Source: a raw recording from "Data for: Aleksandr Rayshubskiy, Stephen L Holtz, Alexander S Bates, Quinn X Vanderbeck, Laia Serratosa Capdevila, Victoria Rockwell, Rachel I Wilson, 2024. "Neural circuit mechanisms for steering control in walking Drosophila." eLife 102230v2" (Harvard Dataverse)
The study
The deposit holds 177 two-photon trials of the central complex in living Drosophila, from four experimental and four control flies. File labels suggest GCaMP6f in E-PG compass neurons (60D05) and the ATP-gated channel P2X2 in P-EN1 neurons, with puffs (presumably ATP) meant to activate P-EN1; controls lack the P-EN1 driver. All of this is inferred.

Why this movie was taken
It is one puff trial of the experimental genotype, not chosen for its content. The fly is inferred to be tethered on a ball; walking is not shown. Top: green is channel 1 (inferred GCaMP6f, brighter when calcium rises), magenta the red detector (source unknown). Bottom: green dF/F of the same field, black-red-yellow-white for 0 to 1.1; F is each pixel's 20th percentile. 250 frames, 0.2421 s each, 0 to 60.5 s. Inferred puffs at 9.0, 19.9, 28.2, 42.4 and 51.8 s; substance, dose and site unrecorded. Each frame averages 3 volumes of 16 planes, so depths overlap. Spatially smoothed, no motion correction: brain movement can alter dF/F. Neuropil, orientation and scale are not given.

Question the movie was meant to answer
Does the green signal change over the trial, where in the field, and is any change related in time to the puffs?

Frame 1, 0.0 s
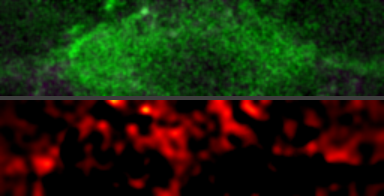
The tissue is probably a central-complex neuropil filled with the processes of E-PG compass neurons. It glows because GCaMP6f brightens when calcium enters active cells. In other work, E-PG dendrites tile the ring-shaped ellipsoid body and their axons reach the protocerebral bridge. Mutual excitation and broad inhibition there keep one group of cells active, a "bump" that tracks heading. P-EN1 neurons receive E-PG input in the bridge and project back to the ellipsoid body with an offset, so when the fly turns, stronger P-EN1 drive on one side pushes the bump around. If P-EN1 cells carry P2X2, puffed ATP should open this cation channel and depolarise them, testing whether they can move E-PG activity without a real turn.

Nine seconds before the first inferred puff, the E-PG processes form a broad arch, brighter in one flank and darker beneath its middle. That brightness mixes calcium with indicator level and neurite density, so the brighter flank need not be the bump. Relative to each pixel's own low baseline, the rises are modest, scattered and partly outside the arch, with no single coherent peak. Much of this is probably noise or slight brain movement, so heading activity cannot be located yet.

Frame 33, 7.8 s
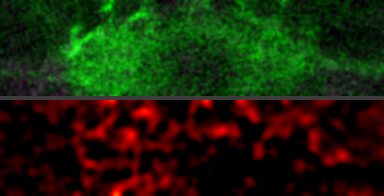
Before any puff, the E-PG population seems to hold a fairly steady state, with a weak bias toward the arch's brighter flank. From about 1.2 to 6.6 s, GCaMP6f there is repeatedly a little above its own baseline, while the lower part of the opposite flank and the nearby dark middle mostly stay at or below theirs. Because this comparison is made pixel by pixel, uneven labelling alone would not produce it. A bump held in place by recurrent excitation and broad inhibition could, and if so the fly's internal heading is probably not sweeping around. The bias is patchy and less clear at 7.8 s, so slow drift remains possible.

The strongest rise, at 3.9 s, runs along the arch's outer edge and a thin process beyond the opposite flank, and is gone by 5.1 s. That edge-hugging pattern suggests the brain shifted briefly, not a calcium burst. Later puff responses must exceed this level of spontaneous change.

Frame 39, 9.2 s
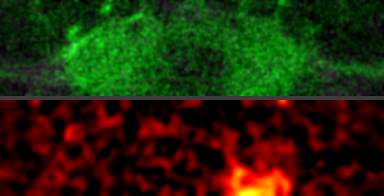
Within about a quarter second of the inferred puff at 9.0 s, a local group of E-PG processes switches on at the base of the formerly dimmer flank. GCaMP6f jumps there in a single frame to roughly 0.8 above baseline, fading upward through that flank, where signal had mostly sat near its low baseline. The raw fluorescence brightens in the same place, while the opposite flank shows only weak, scattered rises.

This is the rapid, localised response expected if ATP opened P2X2 in P-EN1 cells and they excited E-PG partners in one sector, seeding a new bump. One response cannot exclude a spontaneous bump jump or a direct effect of the puff.

The brain probably shifted first: at 8.7 and 9.0 s, rises trace the opposite flank's outer edge and the thin lateral process. Those outlines fade by 9.2 s as the broad patch appears, so sideways movement explains it poorly, though a depth shift remains possible.

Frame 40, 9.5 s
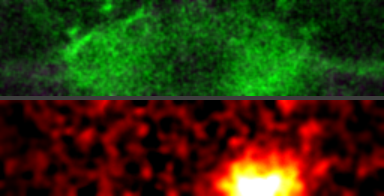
The E-PG group that switched on after the puff is now driven harder in the same place, rather than passing its activity around the arch. Within a quarter second, GCaMP6f at the base of this flank climbs from about 0.8 above baseline to the top of the scale (1.1 or more), and the surrounding rise becomes a rounder, graded patch. The raw signal brightens with it. Such growth suggests continuing excitatory input, probably from P-EN1 cells whose P2X2 channels are still open, perhaps amplified by E-PG recurrence, although calcium build-up and indicator lag also contribute. The patch meets the field's lower edge, so its true peak may lie outside view.

The opposite flank keeps weak, patchy signal and looks slightly dimmer in the raw image. Broad inhibition from a winning bump could do this, but the difference is close to noise. The strengthening without matching edge outlines makes a sideways shift still less likely.

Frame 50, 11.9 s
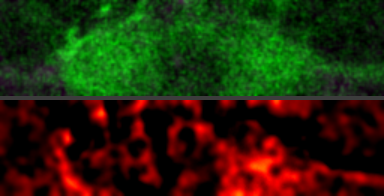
The strong E-PG burst ends quickly, but the same sector stays mildly active instead of returning to its pre-puff state. GCaMP6f at the base of this flank falls from the top of the scale to roughly 0.7 above baseline by 10.0 s and about half that peak or less by 10.2 s, as the raw signal dims. It then fluctuates at this lower level through 11.4 s, spread more loosely up the flank.

The fast fall suggests that the intense drive was brief, probably because ATP cleared or inhibition caught up. The remainder outlasts GCaMP6f's usual subsecond decay, so E-PG cells are probably still firing, held by recurrent excitation as a new bump or by lingering P-EN1 drive. No peak travels to the opposite flank, though one could have moved below the field.

At 11.9 s, the opposite flank's outer edge and the lateral process light up as outlines, so the brain has probably shifted, and the patch's apparent climb is unreliable.

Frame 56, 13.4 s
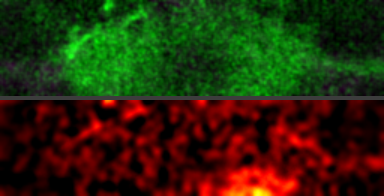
The E-PG cells in the puff-responsive sector fire again in two brief surges, though the last inferred puff was more than three seconds earlier. GCaMP6f in the lower flank climbs to roughly 0.8 above baseline at 12.4 s, falls to about half that or less by 12.9 s, recovers at 13.1 s, then contracts to the flank's base by 13.4 s. The 12.4 s surge outlasts the edge outlines, so the climb noted at 11.9 s was probably at least partly neural.

Return to the same sector favours a local E-PG bump kept alive by recurrent excitation and waxing and waning with its inputs, perhaps as the fly moves. Residual ATP acting on P-EN1 cells could also re-excite it. The opposite flank gains no comparable patch, so the activity has not visibly crossed the arch. By 13.1 to 13.4 s the brain is back in place, so the final contraction is probably neural: the bump narrowed, or its peak slid below the field.

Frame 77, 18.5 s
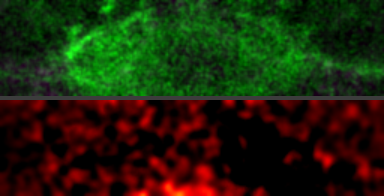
The E-PG cells in the puff-responsive sector keep firing until 17.7 s, then fall nearly silent within about a quarter second as activity appears beneath the arch's dark middle. Until then, GCaMP6f at the flank's base waxes and wanes: it flares up the flank near 13.9 s, is weakest around 15.6 s and recovers by 17.5 s. At 18.0 s it has dropped to about a quarter of its level one frame earlier, and by 18.2 s a new patch lies beside the flank. By 18.5 s most of the flank is at or below its low baseline and dimmer in the raw signal, while the patch reaches roughly 0.6 and its centre has edged toward the opposite flank.

Loss in one sector with gain in its neighbour is what a bump moving around the ring would produce, with broad inhibition silencing the cells it left. The sequence suggests a quick hop out of the sector followed by a slower slide, although part of the path may lie below the field. The move precedes the next inferred puff at 19.9 s, so a turn or internal drift is a likelier cause than fresh ATP. More than eight seconds of persistence favours recurrent excitation over lingering P-EN1 drive, without excluding it. The brain is not displaced sideways at the handover, so simple movement explains it poorly.

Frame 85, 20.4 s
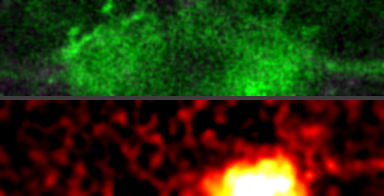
The second inferred puff switches on the same E-PG sector as the first, although activity had been moving away from it. From 18.7 to 19.7 s the patch beneath the arch's dark middle slides slowly toward the opposite flank's inner base, where GCaMP6f roughly doubles, while the puff-responsive flank stays silent, as expected if the bump suppresses that sector. By 20.2 s, about 0.3 s after the puff, GCaMP6f at that flank's base has jumped to about 0.8, with a weaker tail toward the middle. At 20.4 s it exceeds the scale over a broad area, the raw signal brightens, and the middle patch is nearly gone.

Recurrence with similar timing makes a chance bump jump less likely and favours P-EN1 drive through P2X2, which seeds a new bump while broad inhibition probably extinguishes the old one. At 20.2 s both places are active together, so this looks more like one bump replacing another than a smooth slide, though the sampling is coarse. The opposite flank dims by about 5% as the sector fires, which fits that inhibition. The brain is not displaced, and a puff-evoked depth shift is unlikely because other labelled structures hold steady. In two trials from control flies without the P-EN1 driver, puffs evoked no such rise, which argues against a direct effect of the puff.

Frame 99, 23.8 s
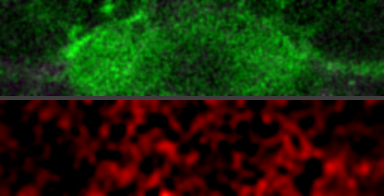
The E-PG sector driven by the second puff shuts down fast, fires again briefly, then falls quiet, so this puff leaves a shorter-lived trace in view than the first. GCaMP6f still reaches the top of the scale at 20.9 s but has shrunk to the flank's base, and by 21.6 s little remains except at the field's lower edge. The sector recovers to roughly 0.8 to 0.9 at 22.1 and 22.6 s, weakens to a band along its outer side by 23.3 s, and is near baseline by 23.8 s.

The rebound, about two seconds after the puff, resembles the surges after the first and suggests that recurrent excitation or residual P-EN1 drive reignites these cells. Its loss weakens the idea that a puff reliably seeds a lasting bump here. The earlier middle patch does not return, and the opposite flank's faint rises at 23.8 s are close to noise, so the bump may have weakened or moved below the field. The lateral process beside the active flank brightens with the rebound and fades with it while the brain stays nearly still, so it probably carries calcium in neurites of the active cells, perhaps E-PG axons to the gall, one of their known outputs (PMC6150698).

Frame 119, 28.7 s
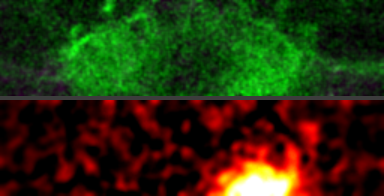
The third inferred puff, at 28.2 s, switches on the same E-PG sector again. That sector is mostly quiet until about 25.5 s, then shows a weak, unsteady rise at its base that is still below about half scale at 27.9 s. This rise precedes the puff, so a faint bump was probably re-forming there or edging in from below the field. GCaMP6f nearly doubles at 28.4 s, the first frame fully after the puff, and by 28.7 s it exceeds the scale across the flank's base as the raw signal brightens.

Activity before the three puffs differed, yet the response site stayed the same. Steady turning input should displace a bump from wherever it sits, so a fixed site better fits strong P-EN1 drive imposed on one sector, probably because the puff reaches a particular subset. Here it may have amplified an existing bump. The opposite flank looks slightly dimmer, as broad inhibition would produce, though the change is close to noise. The brain is not displaced, so movement is an unlikely cause.

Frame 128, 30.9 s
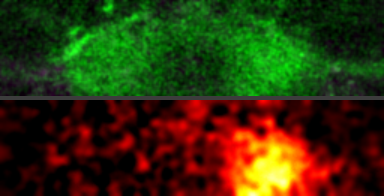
The puff-driven E-PG burst collapses within about a second, then the same flank reignites as a broader bump centred farther up the arch. GCaMP6f at the flank's base falls from above the scale at 28.7 s to roughly half scale by 29.6 s. It recovers at 30.1 s and at 30.4 s flares across the lower and middle flank, dips sharply at 30.6 s, then returns to about 0.9 over the same broad area by 30.9 s, as the raw signal brightens there too.

A rebound two to three and a half seconds after the puff has now followed all three, which suggests that it belongs to the response: recurrent excitation probably rebuilds a bump once the initial drive or an inhibitory overshoot fades, though residual ATP on P-EN1 cells could also do it. The higher centre may mean that the bump moved along the ring. Outlines of the opposite edge and lateral process at 30.1 s show brief brain movement, but they are largely gone at 30.4 s and absent at 30.9 s, so a sideways shift explains the two flares poorly. The opposite flank gains no patch.

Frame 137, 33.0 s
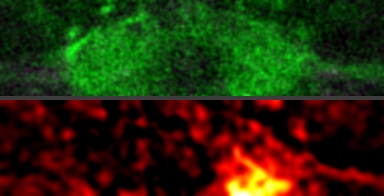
The E-PG bump that re-formed after the third puff retreats toward the flank's base without going out. GCaMP6f stays high across the lower and middle flank at 31.1 s, then drops within half a second to a patchier signal, as the raw image dims. The middle flank remains only weakly active, while the base holds at roughly 0.6 to 0.8 and climbs to near the top of the scale by 33.0 s.

Losing the upper cells while the base keeps firing suggests that the bump narrowed, or moved back along the ring and partly below the field. So the higher centre at 30.9 s was a brief excursion, not a lasting move. Activity nearly five seconds after the puff again favours recurrent excitation, though lingering P-EN1 drive remains possible. At 33.0 s the lateral process and a thin streak within the flank stand out, so probable brain movement makes the last brightening and its sharper shape less reliable. The opposite flank still gains no comparable patch.

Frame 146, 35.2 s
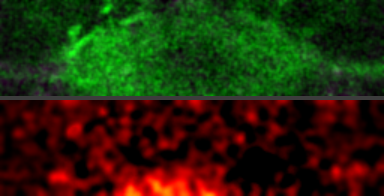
The E-PG cells in the puff-driven sector fire strongly until at least 34.5 s, more than six seconds after the puff, then fall silent as neighbouring cells beneath the arch's dark middle switch on. GCaMP6f at the flank's base stays near or above the top of the scale while its spread up the outer flank grows. By 35.0 s it is close to baseline and the raw signal has dimmed. At 35.2 s much of the lower flank is at or below baseline, while the middle patch reaches roughly 0.6 to 0.7.

This repeats the 18.5 s handover, again without a puff, so the network can probably move its bump away from the imposed sector, through a turn or internal drift. Broad inhibition would explain the abrupt silencing. At 35.0 s neither patch is strong, which argues against a smooth slide within view; the bump may have jumped or passed below the field. A depth shift alone would poorly explain the neighbouring gain.

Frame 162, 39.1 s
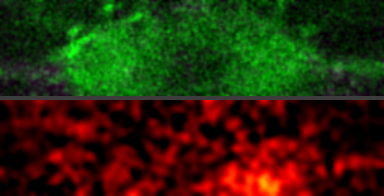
The E-PG bump goes furthest toward the opposite flank, then returns to the puff-responsive sector with no puff to drive it. At 36.0 s GCaMP6f beneath the arch's middle and at the opposite flank's inner base nears the top of the scale, while the lower puff-responsive flank is almost uniformly at or below baseline, as broad inhibition from a strong bump would produce. From about 36.4 s the active band slides back along the field's lower edge, and by 37.9 s its peak is at the puff-responsive flank's inner base. By 39.1 s it reaches roughly 0.7 to 0.8 and spreads up that flank, which brightens in the raw signal.

The gradual return over about two seconds suits a bump moving back along the ring, partly below the field, better than one patch fading while another regrows. A turn or internal drift probably drives it. Nearly 11 s after the last puff, activity here need not reflect ATP, so some earlier late surges may also have been ordinary bump movement. The lateral process on the opposite side brightens by about a quarter from 36.0 to 36.7 s, and the one beside the puff-responsive flank brightens at 39.1 s, while the brain stays in place. These processes therefore probably carry calcium in neurites of whichever E-PG cells are active, perhaps axons to the gall, one of their known outputs (PMC6150698).

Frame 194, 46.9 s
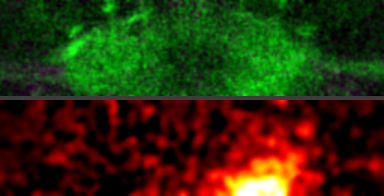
The fourth inferred puff, at 42.4 s, again drives the same E-PG sector, this time where a weak bump already sat. GCaMP6f at the flank's base fades by 40.3 s, then is back to about 0.8 near the field's edge by 41.8 s. By 43.0 s it exceeds the scale across the lower flank and the raw signal brightens. Like the third puff, this one therefore shows amplification in place, not movement of a bump, and P-EN1 drive through P2X2 remains the likely cause.

The burst ends sharply partway up the flank, perhaps because inhibition confines it. By 44.2 s it is weaker and more diffuse, reaching farther up and toward the middle, as expected if inhibition relaxes. The base surges above scale again between 45.7 and 46.9 s. This fourth rebound comes later than the others, so it looks less like a fixed-delay response and more like a persistent bump fluctuating with its inputs, though residual ATP remains possible. The opposite flank gains no patch.

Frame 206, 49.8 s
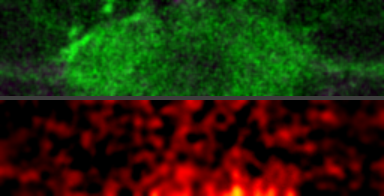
The E-PG bump in the puff-responsive sector keeps flaring until 49.3 s, about seven seconds after the fourth puff, then collapses within half a second. GCaMP6f at the flank's base drops to roughly 0.8 and turns patchy by 47.9 s. It regrows by 48.4 s and at 48.8 s spreads up to mid-flank near the top of the scale, as the raw signal brightens. The patch then shrinks back to the base. Edge and lateral-process outlines at 47.4 to 47.9 s suggest brain movement, but they have largely gone by 48.8 s, so that surge is probably neural: a bump sustained by recurrent excitation and varying with its inputs, although lingering P-EN1 drive remains possible.

By 49.8 s the flank is dimmer, and a weak band lies along the field's lower edge, reaching beneath the arch's middle. It resembles the band at 37.2 s, so the bump may be weakening or moving along the ring partly below view. No puff occurred here, which again points to a turn or internal drift. The opposite flank gains no patch.

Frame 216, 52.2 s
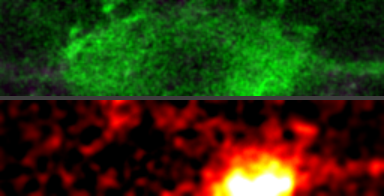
The fifth inferred puff, at 51.8 s, drives the same E-PG sector again, this time from a weak state. The weak band seen at 49.8 s first gathers back into the puff-responsive flank: GCaMP6f at its base reaches about 0.8 to 0.9 by 50.5 s, spreads a little higher by 51.0 s, then falls close to baseline by 51.5 s. So the bump had not left for good; it probably returned briefly along the ring, partly below view, before weakening or slipping out again.

At 51.8 s only a faint rise lies along the field's lower edge. The burst is under way at 52.0 s, and by 52.2 s the flank's base exceeds the scale and the raw signal brightens, while the cells beneath the arch's middle are mostly near or below baseline. Five of five puffs have now activated one fixed site from different starting states, strengthening the case for imposed P-EN1 drive through P2X2. The brain is not displaced, so the raised lateral process beside this flank is probably calcium in neurites of the active cells. Two trials from control flies without the P-EN1 driver show no such puff-locked rise, which argues against a direct puff effect, though puff delivery in those flies cannot be verified.

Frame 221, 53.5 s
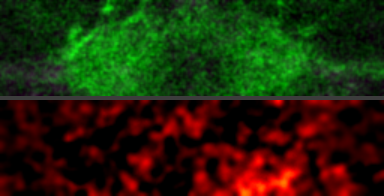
The fifth puff's E-PG burst grows to the strongest of the five, wanes unevenly, then drops abruptly. GCaMP6f exceeds the scale over its widest area at 52.5 s, about 0.5 to 0.7 s after the puff, as the raw signal brightens. It shrinks toward the flank's base but stays near the top of the scale until 53.2 s, then falls to less than half within a quarter second. That drop is about as fast as GCaMP6f usually decays, so most of these cells probably stopped firing almost together, as drive from P-EN1 ended or inhibition caught up. A single low frame cannot yet separate a lasting shutdown from a brief pause. The burst has weakened 1 to 2 s after the puff, as the earlier ones did where they were sampled, which suggests a brief, repeatable input. No neighbouring patch gains, so no handover is visible.

The lateral process and this flank's outer tip brighten with the burst and fade by 53.5 s while the brain stays in place. Calcium spreading through neurites of the active cells is the likelier source.

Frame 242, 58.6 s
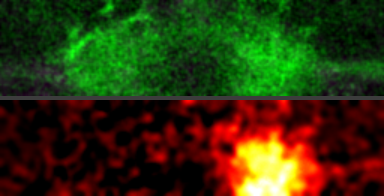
The E-PG sector switches repeatedly between bursts and near silence, ending in a burst almost as strong as a puff response nearly seven seconds after the last inferred puff. The drop at 53.5 s is only momentary: by 53.7 s GCaMP6f at the flank's base is back near the top of the scale, and it declines to roughly 0.8 to 0.9 by 54.4 s. Apart from a weak return at 54.9 s, the sector is then near or at baseline from 54.7 to 56.1 s. It switches on within one frame at 56.4 s, holds at about 0.9 to 56.9 s, and is silent again from 57.1 to 57.6 s. It regrows from 57.8 s and by 58.6 s exceeds the scale across the lower and middle flank, as the raw signal brightens there. The brain hardly moves, so these swings are probably neural.

After such silences, this looks less like lingering P-EN1 drive than a bump re-forming, or returning from below the field, and then amplified by recurrent excitation, perhaps as the fly moves. Late ATP effects or an unrecorded puff remain possible. The last burst sits higher up the flank than the puff responses, and averaged over the base it reaches about 0.9 above baseline, against 1.15 to 1.7 at the five puff peaks. Location alone therefore does not mark a puff response, since this sector also fires strongly unprompted; the repeated short latency and the greater peak do.

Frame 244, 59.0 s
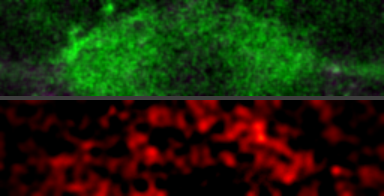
The E-PG sector shuts down almost as fast as GCaMP6f can report, with no puff to time it. At the flank's base, GCaMP6f falls from above the scale to roughly 0.6 to 0.8 in a narrower core at 58.8 s. By 59.0 s the base is mostly near baseline, as the raw signal dims. Most of these cells therefore probably stopped firing nearly together, perhaps because inhibition overtook recurrent excitation or the bump jumped below the field.

Like the sudden losses at 54.7 and 57.1 s, this unprompted ending shows that a sharp collapse need not mark the end of P-EN1 drive, because the E-PG network can probably produce one itself.

A weak arc remains along the flank's outer side and upper arch. The brain is not displaced, so a few cells farther up the flank are probably still firing. The opposite flank gains only faint, scattered rises, possibly released inhibition or noise, so no handover is visible.

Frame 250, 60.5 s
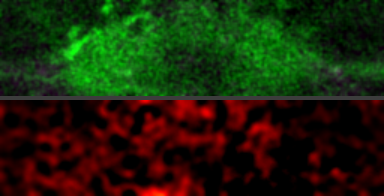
The E-PG sector gives one last weak flicker, then falls silent as a faint handover begins toward the opposite flank. At 59.3 s GCaMP6f is roughly half scale across the middle and lower puff-responsive flank. By 59.8 s weak activity lies both at that flank's base and along the field's lower edge beneath the arch's middle. From 60.0 s much of the lower flank is at or below baseline. The small middle patch is weak at 60.0 s, nearly lost at 60.3 s and about 0.7 at 60.5 s, near the opposite flank's inner base.

This resembles the handovers at 18.5 and 35.2 s, again without a puff, and fits a bump moving along the ring partly below view, with broad inhibition quieting the cells it left. It is weaker and less steady, however, and the recording ends before it can be confirmed; noise remains possible.

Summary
E-PG compass neurons probably sustain one local bump of activity through recurrent excitation and broad inhibition, while P-EN1 input moves it. Here, GCaMP6f showed no clear bump before the first inferred puff, and the later responsive sector was silent. After each puff (9.0, 19.9, 28.2, 42.4, 51.8 s), E-PG processes at the base of one flank brightened within about a quarter second and peaked within a second, as expected if ATP opened P2X2 in P-EN1 cells that excite them. Bursts weakened within 1 to 2 s, but the sector rarely stayed silent. It flared again after every puff and remained active for over eight seconds after the first.

Without a puff, activity hopped beneath the arch's dark middle at 18.2 and 35.2 s as that sector went silent. It slid slowly toward the opposite flank the first time; the second time it reached that flank's inner base at 36.0 s, then slid back over about two seconds. From 53.5 s the sector switched on and off abruptly, and an unprompted burst at 58.6 s approached puff strength before collapsing. At 60.5 s it was quiet, with a faint patch toward the opposite flank. The ring circuit, including P-EN1 excitation of E-PG cells (PMC6150698), is known from other work; this movie shows only calcium.

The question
The movie answers most of it. The green signal clearly changes, mainly at the base and lower part of one flank, with weaker excursions beneath the middle. Increases follow all five inferred puffs at the same site, from different starting states: 9.2 to 9.5, 20.2 to 20.4, 28.4 to 28.7, 42.8 to 43.0 and 52.0 to 52.5 s. The first and second are most persuasive, because the sector was silent beforehand; the others strengthened activity already there. Averaged over the flank's base, puff peaks reach 1.15 to 1.7 above baseline, against at most 0.93 for unprompted bursts, so timing and peak size, not location alone, identify a puff response. Brain movement explains little: brief sideways shifts occurred, notably just before the first burst, but none accompanied the other four, and other labelled structures held steady. Two trials from control flies without the P-EN1 driver showed no puff-locked rise, whereas trials from two more experimental flies did, each at its own fixed site. P-EN1 causation is therefore well supported but not proven, because genotype, puff times and delivery are inferred and P-EN1 cells were not imaged.

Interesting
First, every puff drives the same sector rather than displacing activity from its current position. The puff may reach a fixed P-EN1 subset. I am confident of the site, moderately of this explanation. Moving the pipette while imaging P-EN1 and the whole ring would test it.

Second, the sector reignites after each puff, with variable delay and sometimes within one frame after silence (56.4 s). Recurrent excitation could rebuild a bump, but residual ATP or a bump returning from below the field could look similar. Confidence is high that flares recur, low for mechanism. Faster ATP washout, full-ring imaging and silencing E-PG output would separate these.

Third, activity leaves for the middle without a puff (18.2, 35.2 s) while the sector falls silent, suggesting that ongoing turning signals or drift can override an imposed position. The opposite flank also dims slightly, by roughly 1 to 5%, when the sector fires, as broad inhibition would predict. Confidence is fairly high for the handover, low for cause. Aligning these events with ball rotation, in full-ring recordings, would test it.

